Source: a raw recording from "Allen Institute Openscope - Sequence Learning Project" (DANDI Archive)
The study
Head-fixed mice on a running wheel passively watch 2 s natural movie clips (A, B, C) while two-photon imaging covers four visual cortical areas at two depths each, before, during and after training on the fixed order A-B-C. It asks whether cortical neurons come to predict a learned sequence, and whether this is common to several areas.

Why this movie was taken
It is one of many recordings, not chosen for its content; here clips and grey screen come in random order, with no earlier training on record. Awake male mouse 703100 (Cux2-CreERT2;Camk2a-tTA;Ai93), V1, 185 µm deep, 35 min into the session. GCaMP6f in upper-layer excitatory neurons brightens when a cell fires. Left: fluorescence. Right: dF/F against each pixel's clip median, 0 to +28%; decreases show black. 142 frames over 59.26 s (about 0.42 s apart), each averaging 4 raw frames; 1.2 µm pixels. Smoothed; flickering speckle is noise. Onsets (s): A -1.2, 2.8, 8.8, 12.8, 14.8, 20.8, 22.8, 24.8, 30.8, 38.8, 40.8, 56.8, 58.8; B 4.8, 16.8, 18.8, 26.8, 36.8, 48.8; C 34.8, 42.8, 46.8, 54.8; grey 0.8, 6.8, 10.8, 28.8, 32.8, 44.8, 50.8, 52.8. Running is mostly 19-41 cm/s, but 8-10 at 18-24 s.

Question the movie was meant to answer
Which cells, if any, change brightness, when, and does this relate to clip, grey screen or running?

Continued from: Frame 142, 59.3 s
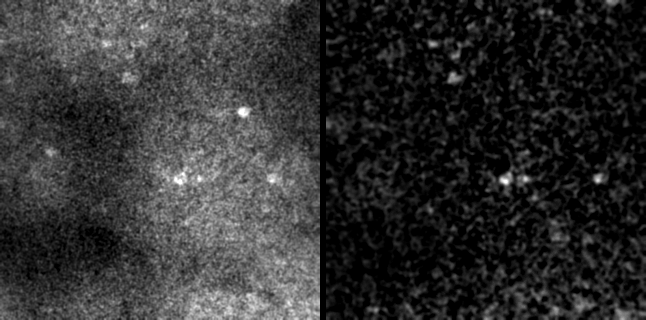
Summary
Layer 2/3 pyramidal neurons of V1 combine visual, local recurrent and behavioural-state input, while inhibition generally keeps firing sparse. GCaMP6f reports their bursts as calcium rises, which fade once spiking slows. Only a few cells were bright at once, usually for about a second or less. One exception stayed at the dF/F ceiling from about 1.7 s until 6.3 s, through grey, A and B, and never did so again.

Clip starts often recruited small groups, and some of their members came back whenever the same clip did. Within a clip, firing passed to other cells, for example through B at 27.3-28.6 s and C at 55.5-55.9 s. Grey was usually quieter, but some cells fired at 30.7, 45.8 and 52.1 s. Each repeat mixed familiar cells with partners seen only once, as expected from V1's well-timed but stochastic responses to movies (PMC8397750).

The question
Many cells changed brightness, and a few did so with one clip. The clearest prefers A: an upper-field cell fired within about 0.6 s of eight of the twelve A starts (2.8, 8.8, 12.8, 14.8, 22.8, 24.8, 30.8 and, weakly, 58.8 s) and in no B, C or grey. A right-side cell fired 0.4-0.9 s into eight of the twelve, also only in A. For C, an upper-central cell fired 0.9-1.1 s in at 35.7, 47.9 and 55.9 s but not in the second C; a lower-right-corner cell fired in the first three, and once in A. B was weakest: one cell answered its first two showings only, and a dim lower-field cell its last three. No cell was clearly grey-driven. The A cells and the diffuse signal were missing at 20.8 s, when running was slow, but A cells also failed during fast running and recovered before it resumed, so one slow period cannot measure its effect.

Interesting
1. Diffuse dF/F rose after most clip starts, within 0.6 s for A and nearer 0.6-1.0 s for B and C, and fell below its median in grey. It is probably synchronous axonal and dendritic input, which in V1 is more reliable than single cells (PMC5519560). Confidence is fairly high: the tissue barely shifted, the rise was weaker over shadowed tissue, unlike an even light leak, and V1 of a stationary mouse in this dataset showed onset-linked rises too. A shutter-closed control would finish the test.

2. Different cells mark different moments of C: the lower-right-corner cell, then the upper-central cell, then a cell below centre as C ended (37.0, 45.0, 48.8 s). This could reflect tuning to successive image features or local network dynamics. Confidence is moderate for the order and low for the cause. Present shuffled or time-shifted frames of C over many trials.

3. A thin process right of centre stayed lit in place at 52.1-53.0 s during grey, which may be dendritic calcium from back-propagating spikes or a local event. Confidence is low to moderate. Image the process and its soma together at higher speed, and check whether dendritic events ever occur without somatic ones.

